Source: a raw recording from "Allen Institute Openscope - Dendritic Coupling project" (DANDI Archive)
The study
Awake head-fixed mice, free to run on a wheel, watch a screen while a dual-beam two-photon mesoscope records two depths of a visual cortical area at once. Mice were habituated to Gabor-patch sequences and natural movies whose patterns are violated in later sessions. The project asks whether coupling between apical dendrites and cell bodies depends on how well visual input matches predictions.

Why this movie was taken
It is one recording of many, not chosen for what it shows. Male mouse 644972 (Rbp4-Cre;Camk2a-tTA;Ai93, 161 days old), anteromedial visual area; GCaMP6f in layer 5 pyramidal neurons, brighter when calcium rises. Left panel: nominal depth 12 µm, aimed at apical dendrites. Right: 297 µm, aimed at cell bodies. A bright cell can ghost at the same spot in the other panel. Gabor sequences run throughout (four 0.3 s images, 0.3 s blank, every 1.5 s); violating sequences at 7.8-13.5 s and 37.9-40.6 s. Mean running speed is listed as 0 throughout. Clip 0-50.11 s, 160 frames, each averaging 3 raw frames (9.5 Hz); motion-corrected and denoised by the authors, fixed contrast set separately per panel, gamma 0.7. Scale not recorded.

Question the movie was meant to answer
How does activity in each plane vary over time, and does it differ between regular and pattern-violating sequences?

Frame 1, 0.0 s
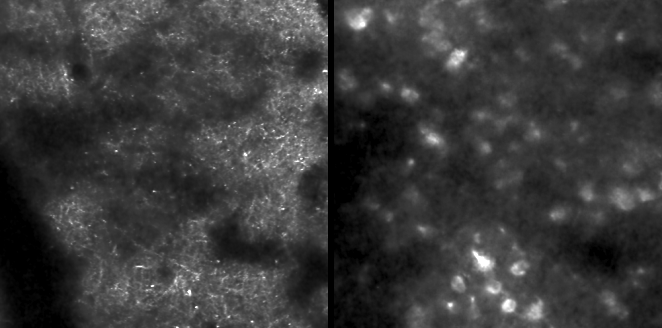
Layer 5 pyramidal neurons are being sampled at both ends: their apical tufts just beneath the pia, and their cell bodies about 285 µm deeper. In other work, the basal and perisomatic dendrites of such cells receive much of the local and feedforward drive, while the tufts in layer 1 collect long-range feedback. Back-propagating action potentials and dendritic calcium spikes link the two compartments, so a mismatch between prediction and input might alter their coupling. GCaMP6f reports the calcium these events admit, though its decay over hundreds of milliseconds will blur responses to successive 0.3 s images.

At the start, with the mouse still and a regular sequence running, the superficial plane holds a dense mesh of fine processes and bright puncta, probably tuft branches and spines or branches cut in cross-section. The dark gaps are probably surface vessels and their shadows. Deeper, scattered somata stand out, and several in one cluster form rings because GCaMP is largely excluded from the nucleus. Smaller bright spots may be ascending apical trunks. The brightest somata may be active or simply express more indicator; one frame cannot separate these. This is the baseline before the first violation at 7.8 s.

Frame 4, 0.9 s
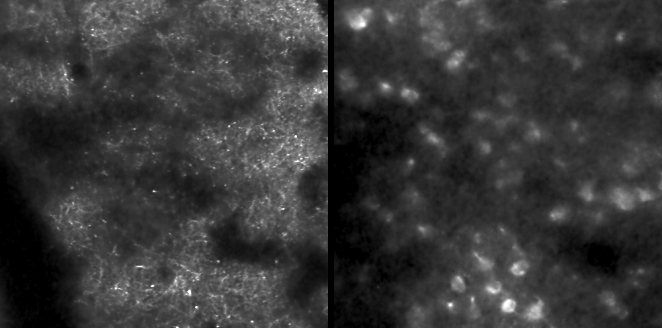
Several layer 5 neurons are ending brief firing episodes, each on its own schedule. In the deep plane, the cluster cell with a tapered process is brightest at 0.0 s, has lost about a third of its extra GCaMP6f signal by 0.3 s and most of it by 0.6 s. A neuron outside the cluster roughly doubles its extra signal to peak at 0.3 s and then fades, and one nearer the top of the field also climbs to a peak at 0.3 s before dropping by 0.6 s. A small soma beside another brightens modestly by 0.9 s. These falls of a few hundred milliseconds fit calcium clearance after short spike bursts, convolved with indicator decay.

This partly settles the opening ambiguity: those cells were active, whereas the ring-shaped neighbours hold steady, so their brightness probably reflects expression or resting calcium. Staggered timing suggests cell-specific drive, perhaps by different Gabor images, though spontaneous firing is equally possible.

The tuft mesh barely changes, apart from a few puncta dimming, so no widespread tuft event accompanies the somatic transients.

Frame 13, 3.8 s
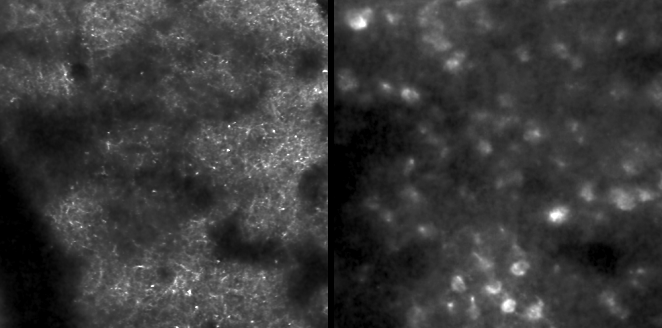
One layer 5 neuron beside the dark, probably vascular gap fires strongly while most of its neighbours stay quiet. Its soma is steady through 3.2 s, then far brighter by 3.8 s, a fast rise that fits a spike burst letting calcium in. Counting back from the 7.8 s violation in 1.5 s steps puts a regular sequence onset near 3.3 s, so an early Gabor image may have driven it. However, the soma showed no comparable rise after the onset expected near 1.8 s, so the response is either unreliable or spontaneous.

Earlier, the obliquely elongated cell above the cluster loses signal between 0.9 and 1.9 s, and the small soma that brightened at 0.9 s also dims. The ring-shaped cells remain stable.

In the tuft plane, one short branch brightens by 3.8 s, and so does a separate mid-field punctum, the strongest change in the mesh. Neither lies at the active soma's position, so they are not its ghost. The punctum starts up within about one sample of the soma, as a branch of the same cell would if spikes or a dendritic event filled it with calcium, but one coincidence is not evidence of soma-tuft coupling.

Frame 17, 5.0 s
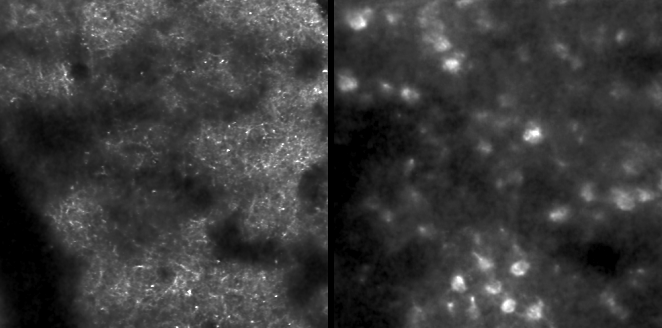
A small group of layer 5 neurons becomes active together as the first neuron's burst ends. The soma beside the dark gap stays bright to 4.1 s, then declines through 5.0 s as calcium clears faster than new spikes replenish it. An upper-field soma is already rising at 4.4 s and peaks at 5.0 s. A mid-field neuron climbs from 4.7 s, and the leftmost cluster cell and a soma at the field's edge build over the same interval, while the oblique cell above the cluster peaks near 4.7 s and slips back. The deep background also brightens by about a tenth at 4.7 s, probably many weakly active or out-of-focus cells and processes, so this is a modest wave of shared activity rather than isolated bursts.

The next regular onset falls near 4.8 s. Several rises begin before it, so the first image cannot have started them; late images, the blank or spontaneous network activity remain possible.

In the tuft plane, the short branch fades by about 4.7 s, a brief, local event. The mid-field punctum instead declines slowly alongside the soma beside the gap. A few other puncta brighten, but the mesh shows only a faint rise.

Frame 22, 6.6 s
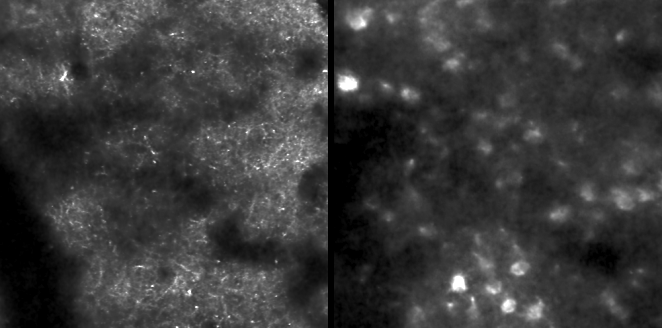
Two of the layer 5 neurons from the previous wave fire again near the regular onset expected at 6.3 s, while the others fall silent. The mid-field and upper-field somata lose most of their extra signal by 5.7 s, so their bursts have ended. The leftmost cluster cell and the soma at the field's edge both sag by 6.0 s, then both brighten sharply at 6.3 s. The edge soma climbs much further by 6.6 s, suggesting continued spiking, and the cluster cell stays high. Both had also risen around the 4.8 s onset, so they may share input tied to the start of a sequence, although their earlier rises had begun before that onset and two coincidences could be chance. Most ring-shaped neighbours stay steady.

In the tuft plane, a short branch beside a dark gap and a second mid-field process with its puncta brighten at 6.3 s and persist to 6.6 s. Neither lies over the active somata, so ghosting is unlikely. Back-propagating spikes, dendritic spikes or shared visual input could explain the timing, but without traced branches it is not evidence of coupling within one cell.

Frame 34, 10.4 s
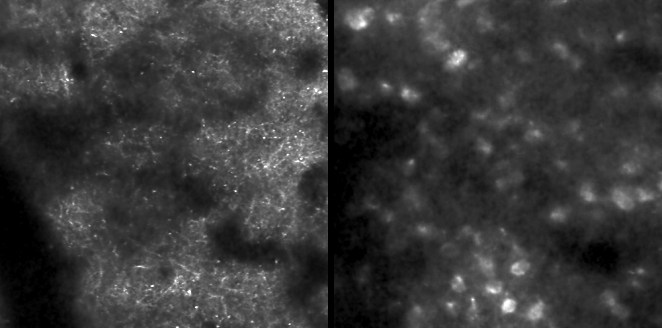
Layer 5 activity falls quiet as the first violating sequence begins, and then a single neuron fires strongly during the second. The edge soma and the leftmost cluster cell lose most of their GCaMP6f signal by 7.2 s, so their bursts ended before the violation and its onset did not silence them. The cluster cell shows no clear new rise after the 7.8 or 9.3 s onsets, which weakens the suggestion that it follows the first Gabor image.

Most somata stay steady through 9.8 s, apart from a small upper-field soma that brightens briefly at 9.5 s. By 10.4 s an upper-field neuron, overlapping or beside a dimmer soma, brightens sharply, probably from a spike burst. This falls near the fourth image, the one that carried the violation in related published work (PMC10860604), but one event cannot separate surprise from spontaneous firing.

In the tuft plane, the branch by the dark gap fades by 7.2 s. The mid-field process also dims by 7.2 s, then flares again at 7.6-7.9 s. This second calcium entry begins before the 7.8 s onset, so the violation did not start it. Neither violating onset brings a mesh-wide rise.

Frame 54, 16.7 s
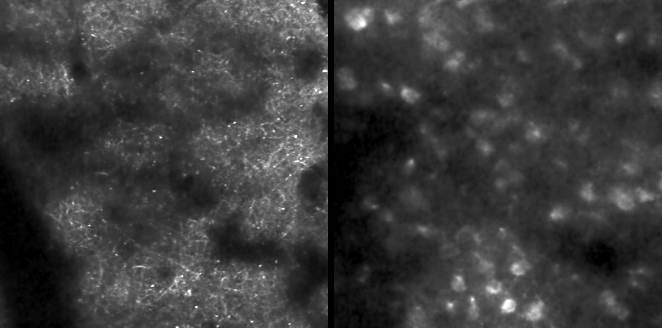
Layer 5 keeps firing one or two cells at a time through the rest of the violating block and into the return of regular sequences. The upper-field neuron's GCaMP6f signal peaks at 10.7 s, falls by 11.3 s and is near baseline by 12.6 s, so its burst ended without recurring. A soma beside the right-hand group begins to rise at 11.0 s, early in the third violating sequence, peaks at 11.3 s and has faded by 12.6 s. No strong burst follows in the fourth. At 14.2-14.5 s, during the first regular sequence after the block, a compact cell or apical trunk beside the dark region flares and a mid-field soma brightens modestly; both subside by 15.8 s. Similarly sparse firing on both sides of the boundary gives no clear population response to surprise.

In the tuft plane, scattered mid-field puncta are brighter at 11.3 s than at 12.6 s. They could belong to one branching tuft or several cells. Their coincidence with the somatic flare could reflect shared input or coupling, but no branch links them.

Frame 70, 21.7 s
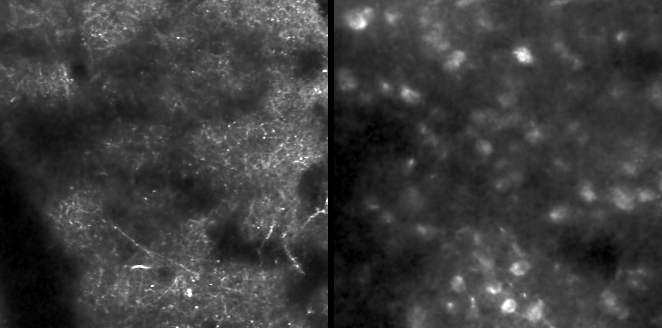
Calcium enters long stretches of several tuft branches almost at once, and it does so during regular sequences. Through 21.4 s the beaded branches beside the right-hand dark gap, a long thin process on the far side of the tuft plane and a short curved process are at or near their resting levels. By 21.7 s all three have brightened in the same sample. Back-propagating bursts or dendritic spikes could do this, in one cell or several cells with common input.

In the deep plane, neurons take turns. Two edge somata flare at 18.3 s and 18.6 s, the second near the cluster's lower border. The soma above the dark region starts at 19.2 s, probably during the fourth image, and peaks near 19.5 s. At 20.8 s two upper-field somata brighten: the one that fired at 10.4 s fades after 21.1 s, while the other stays strongly bright through 21.7 s, suggesting sustained firing. That firing begins about 0.9 s before the tuft branches light up, a long delay for simple back-propagation, and no trunk links them, so coupling is unproven. Strong dendritic calcium evidently does not require a violation.

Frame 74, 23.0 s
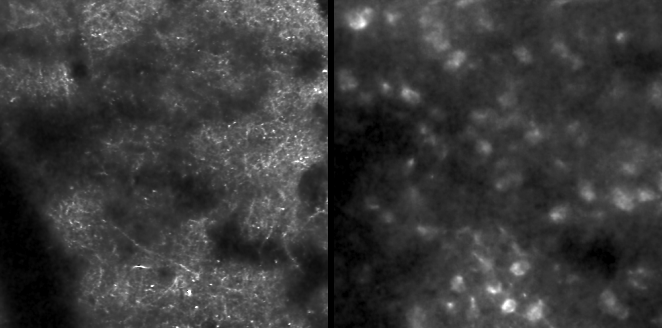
Several tuft branches complete a shared calcium transient, then clear it together. The long thin process, the beaded branches beside the dark gap, the branch at the field's edge and the short curved process peak near 22.1 s, are still strong at 22.4 s, and are sharply dimmer by 22.7-23.0 s. Because they rise in one sample and fall together while the surrounding mesh stays steady, real calcium entry is more likely than an axial shift. One neuron's branching tuft is a good candidate: in sparsely labelled layer 5 neurons of primary visual cortex, sibling tuft branches rise together and branch-specific events are rare (PMC6974354). Common input to several cells remains possible. The curved process clears slightly more slowly than the beaded branches, a difference that local calcium load or a separate cell could produce.

The sustained upper-field soma declines from 21.7 s, while the branches are still rising, and is near baseline by 22.7 s. This weakens the case for it as their source without excluding it. A compact spot in the deep cluster tracks the tuft event, but it lies beneath bright tuft puncta and is probably a ghost. The peak falls mid-sequence, with no violation.

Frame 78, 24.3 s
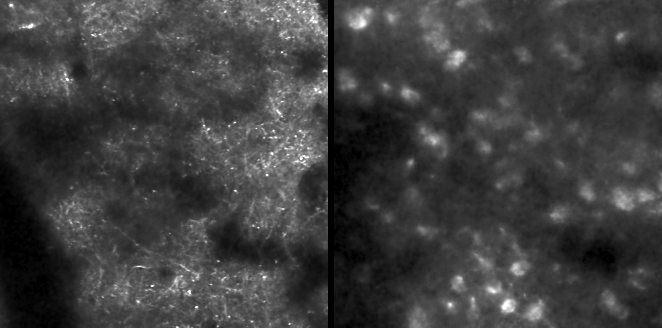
A wave of activity begins in both planes around the regular onset expected at 24.3 s. Beside the dark region, the soma that peaked at 0.3 s begins to brighten at 24.0 s and rises sharply by 24.3 s, consistent with a growing spike burst. The brighter upper-field soma and a soma at the cluster's lower border join mainly at 24.3 s, and the deep field brightens by about a tenth over most of its area, while the ring-shaped cluster cells mostly hold steady. The first cell's early rise falls in the blank, so a purely onset-driven response is unlikely for it; anticipation, a late response to the preceding image or spontaneous firing remain possible.

In the tuft plane, a short process in the upper corner lights up by 23.3 s and stays bright, suggesting sustained or repeated calcium entry. The bright soma beneath it does not change, so ghosting is unlikely. At 24.3 s an oblique process and many scattered puncta brighten, and most of the mesh rises by several percent, the first broad tuft rise of the clip. Its breadth suggests many tufts sharing input or network activity rather than one cell's dendritic spike. The curved process is back at its resting brightness.

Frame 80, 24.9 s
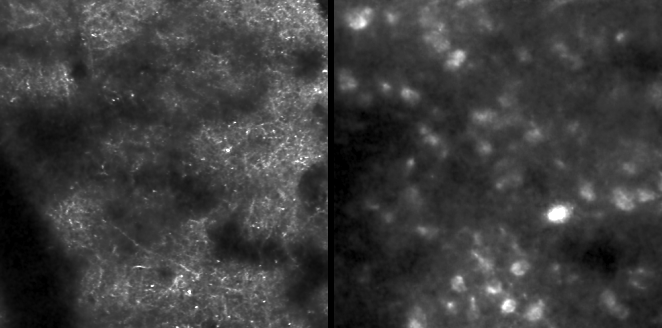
The wave in layer 5 reaches its height, with one especially strong burst at its end. At 24.6 s several somata are bright together: the one beside the left-hand dark region, one at the cluster's lower border, which flares most steeply, and a mid-field cell. Most of the deep field is raised by about a tenth, probably from many weakly active or out-of-focus cells and processes. The soma between the right-hand group and the deep dark gap is dim at 24.3 s, clearly bright at 24.6 s and brighter still by 24.9 s. Such a stepwise climb fits spikes adding calcium faster than the cell clears it, although the display saturates and hides the peak. The first or second Gabor image could have driven it, but it may simply have joined a network-wide event. By 24.9 s the earlier cells are fading, and most ring-shaped neighbours change little.

In the tuft plane, the broad rise is still visible at 24.6 s and nearly gone by 24.9 s, and the upper-corner process dims steeply. A mid-field punctum climbs with the bursting soma, as the same punctum did at 3.8 s. It lies away from the soma's position, so ghosting is unlikely. A repeated match suggests a branch of this cell, or an input they share.

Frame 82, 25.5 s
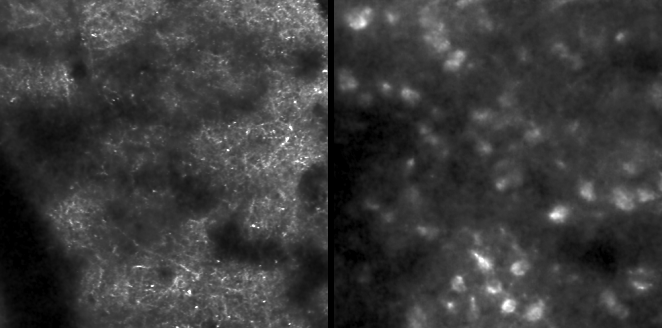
Layer 5 firing passes to new neurons late in the regular sequence as the strong burst ends. The soma between the right-hand group and the deep dark gap starts to fall by 25.2 s and has lost about half its displayed peak by 25.5 s, though it stays above its pre-burst level. Its calcium is now clearing faster than any remaining spikes restore it; the clipped peak prevents a decay estimate.

The oblique cell above the cluster brightens by 25.2 s and rises further to 25.5 s, including its narrow, possibly dendritic, end, so spikes probably filled both parts with calcium. It also peaked near a sequence's end at 4.7 s, but two events cannot establish image or blank tuning. An edge soma beyond the dark gap brightens mainly at 25.5 s, while the cell at the cluster's lower border dims by 25.2 s.

In the tuft plane, the mid-field punctum fades with the first soma. A small row of puncta nearer the edge brightens by 25.5 s, in step with the oblique cell and away from any newly active soma's position. The row did not rise with that cell at 4.7 s, so local dendritic calcium or chance fits as well as a shared parent neuron.

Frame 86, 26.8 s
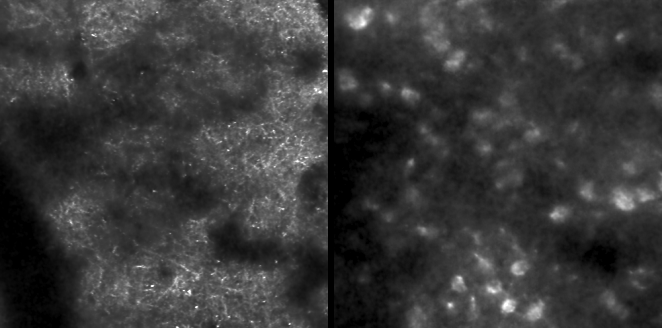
Layer 5 firing subsides across the next regular sequence, with no new strong burst following the onset expected at 25.8 s. The oblique cell above the cluster loses signal in both its soma and its narrow end by 25.8 s and fades further by 26.2 s, so calcium is clearing from both parts together. The edge soma beyond the dark gap declines over the same period, and a mid-field soma dims by 25.8 s. The soma that burst at 24.9 s drops more slowly and flattens above its earlier dim state, probably from residual calcium or a few remaining spikes. The oblique cell's failure to fire again as this sequence begins argues against a simple onset response. Only a soma in the right-hand group brightens modestly at 26.8 s, near the fourth image, which may be the start of firing.

In the tuft plane, the short branch and puncta toward the edge fade by 26.2 s, a brief local dendritic event. The mesh otherwise holds steady, so a regular sequence alone does not reliably recruit either compartment.

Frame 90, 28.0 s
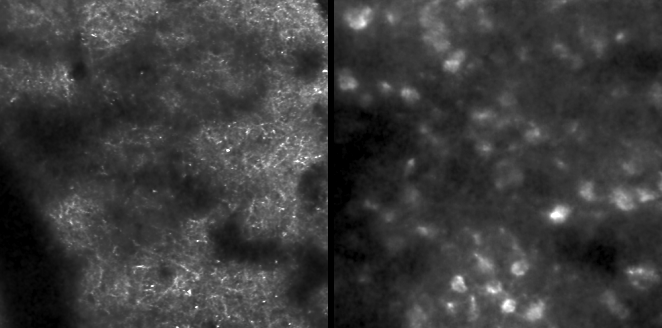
A second wave gathers in layer 5, starting around the regular onset expected near 27.3 s. The edge soma that fired at 6.3-6.6 s brightens from 27.1 s and peaks at 27.4 s, and the leftmost cluster cell, its partner at 6.3 s, rises by 27.7 s. The soma between the right-hand group and the deep dark gap stays on its raised plateau through 27.7 s, then brightens sharply by 28.0 s, so it probably fires a fresh burst, around the third image. It rose earlier in the sequence at 24.6 s and skipped the one between, so it is not reliably locked to one image. Beyond the gap, a bright patch lights up at 28.0 s beside, not on, the patch that peaked at 25.5 s. It is probably a neighbouring cell, or another part of the same one. Shared input or chance could align these cells.

The right-hand soma that brightened at 26.8 s fades by 27.4 s, so its firing was brief.

In the tuft plane, the mid-field punctum that rose with the soma's bursts at 3.8 and 24.6-24.9 s rises again at 28.0 s, away from the active somata's positions. Three matches out of three make a shared parent cell, or reliably shared input, more likely than coincidence. No extended branch lights up.

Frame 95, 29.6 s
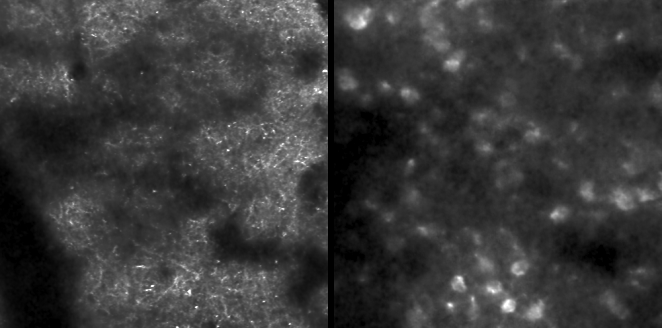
The second wave of layer 5 activity peaks late in the regular sequence and then dies away. An upper-field soma beside a dimmer cell jumps from near baseline to saturation by 28.4 s, still shines at 28.7 s and has lost most of its extra signal by 29.3 s, as expected when a spike burst stops and calcium clears. It is the neighbour of the neuron that burst at 10.4 s, not the same cell. The leftmost cluster cell and a compact cell beside it brighten at 28.4 s, and a soma at the top edge bursts at 28.7 s, near the onset expected at 28.8 s. The deep field as a whole is slightly raised. The soma by the right-hand group holds through 28.4 s and then declines, while the cell beyond the gap fades sooner. No strong burst begins after the 28.8 s onset.

In the tuft plane, puncta in the left-hand patch and a short process flare at 28.4 s and fade by 29.0 s, away from the strongly firing soma's position. The mid-field punctum falls with its partner soma. About a third of the mesh rises slightly at 28.4 s, weaker than at 24.3 s. Shared input could align the planes, and no trunk identifies parent cells.

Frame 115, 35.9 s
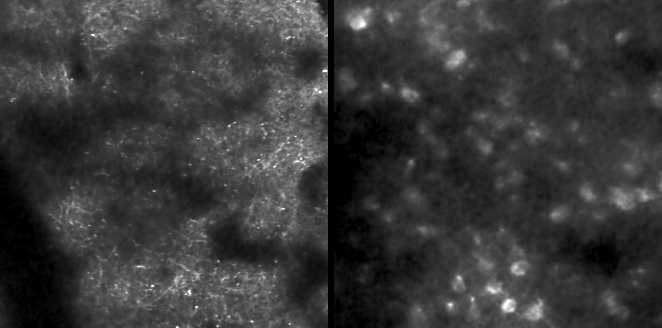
Layer 5 firing stays sparse through several regular sequences, passing between a few upper-field neurons while most of the population is quiet. In the overlapping upper-field pair, the member that burst at 28.4 s still holds some signal at 29.6 s. The other member brightens by 30.6 s, falls back by 31.2 s, rises modestly again at 33.1-33.4 s and once more from 35.6 s, brightening further at 35.9 s. Its rises fall early, late and near the blank of different sequences, so they do not follow one Gabor image. The corner soma saturates at 33.1 s, stays raised for more than a second and has subsided by about 35.0 s, fitting a strong burst and then slow calcium clearance. The soma by the right-hand group finally loses its plateau, and the leftmost cluster cell dims gradually.

In the tuft plane, several bright lower-field puncta fade, while an upright process in the left-hand patch becomes somewhat clearer; such slow changes could include a small change of focus as well as calcium. No mesh-wide transient accompanies the somatic bursts, which leaves a quiet tuft baseline before the 37.9 s violation.

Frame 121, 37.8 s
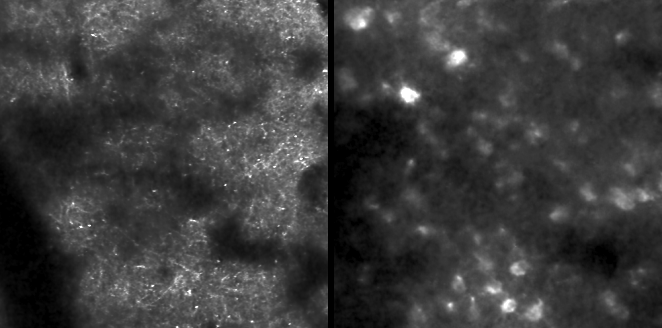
Two upper layer 5 neurons fire together just as the regular block ends. The soma above the dark region, a stable ring through 37.2 s, brightens at 37.5 s and saturates by 37.8 s, with calcium swamping its dimmer centre, as expected of an accelerating spike burst. The brighter member of the upper-field pair first loses signal as its 35.9 s calcium clears, begins to rise at 37.5 s and saturates by 37.8 s. Both rises are under way before the 37.9 s violation, so surprise cannot have started either. The first cell's only earlier burst, at 19.2 s, also began late in a sequence, so a late-image or blank preference is possible, though it skips most sequences.

In the tuft plane, left-hand patch puncta brighten from 37.5 s and a short lower mid-field process peaks at 37.8 s, away from both somata's positions. They are not the left-hand puncta that flared at 28.4 s, so this is not a repeat of that pairing. Over a third of the mesh also rises slightly by 37.8 s, and most of the deep field with it, so a weak shared event precedes the violation.

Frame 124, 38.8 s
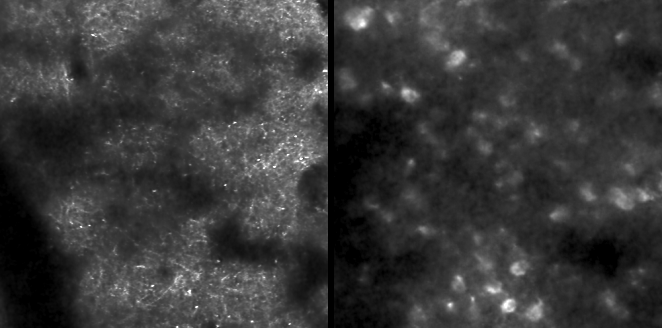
Both upper layer 5 neurons stop bursting and clear their calcium during the first three images of the violating sequence, and no other soma takes over. The soma above the dark region falls steeply by 38.1 s. Its dimmer centre reappears as calcium drains from the saturated state, and by 38.8 s it is close to its earlier ring. The brighter member of the upper-field pair is still saturated at 38.1 s, so some spiking may have continued past the 37.9 s onset, then fades through 38.4 and 38.8 s, when it still holds almost half its displayed peak. Since its burst began before the onset, this overlap shows no response to surprise. The fourth image is only starting by 38.8 s, so any response to it would not yet show.

In the tuft plane, the short lower mid-field process halves by 38.1 s, in step with the first soma, while the left-hand puncta decline more slowly, closer to the second. Shared input or coupling could do this, but the source remains untraced. The slight mesh-wide rise that began before the onset eases back by 38.4 s, so this onset, like the earlier violating ones, recruits no broad dendritic event of its own.

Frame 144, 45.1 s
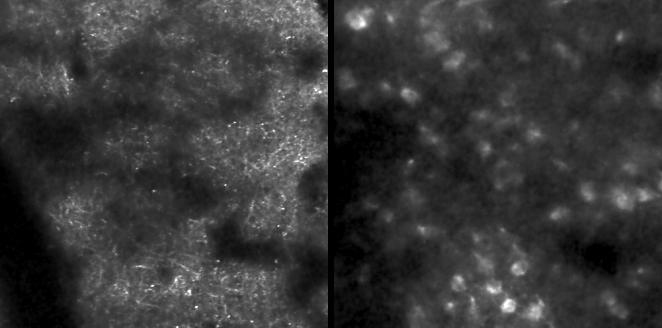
One member of the upper-field layer 5 pair bursts again during the violating block, and firing then returns to isolated events. Its GCaMP6f signal is still falling at 39.1 s, turns upward in the sample beginning at 39.4 s, saturates at 39.7 s and is mostly cleared by 41.0 s. The first violating sequence's fourth image therefore passes without a visible rise. The burst starts close to the second sequence's onset or just before it, although a delayed effect of surprise cannot be excluded. The cell also fired at 35.9 and 37.8 s in regular sequences, so an ongoing active spell explains the burst as well as surprise does.

A mid-field soma brightens modestly alongside it, then returns to a dim ring. The elongated soma beside the dark region, active at 0.3 and 24.3 s, creeps up from about 42 s, jumps around the regular onset expected at 43.9 s, peaks at 44.1 s and is mostly clear by 45.1 s. At 24.0 s it also rose close to an onset, but most onsets leave it quiet.

In the tuft plane, several right-hand puncta dim and a short lower process stays clearer from 41.0 s, gradual changes that could include a small change of focus. No broad dendritic event accompanies either burst.

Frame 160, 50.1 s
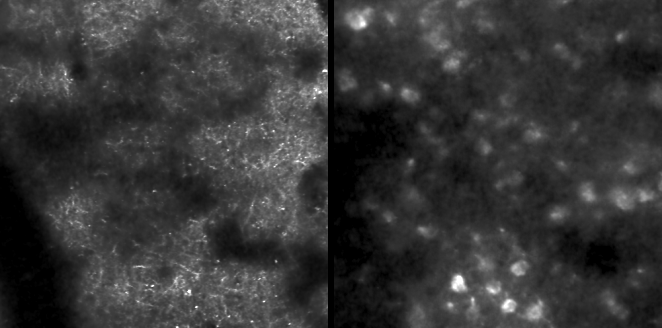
Layer 5 activity stays sparse through the closing regular sequences, with one upper-field neuron firing before a cluster cell bursts. The upper-field soma that burst at 28.4 s begins to brighten by 48.5 s, saturates at 48.9 s, has halved by 49.2 s and is nearly back by 50.1 s. The leftmost cluster cell shows no burst through 49.5 s, then jumps at 49.8 s and is brighter still at 50.1 s as calcium overwhelms its dimmer centre, probably from a spike burst. Its rise lies at the onset expected near 49.9 s, as it did at 6.3 s and roughly at 27.4-27.7 s, but most onsets leave it quiet, so any first-image response is unreliable.

In the tuft plane, a few lower-field puncta flare at 46.0 s without a matching somatic burst, and a process at the left edge flares at 48.9 s with the upper-field soma. The mesh otherwise holds steady. Across the clip, single bursts and local dendritic events occur in both sequence types, whereas the multi-cell waves, the broad mesh rise at 24.3 s and the extended branch event at 22.1 s fall in regular sequences. Six violating sequences are too few to exclude a surprise effect, and untraced branches leave coupling suggestive at best.

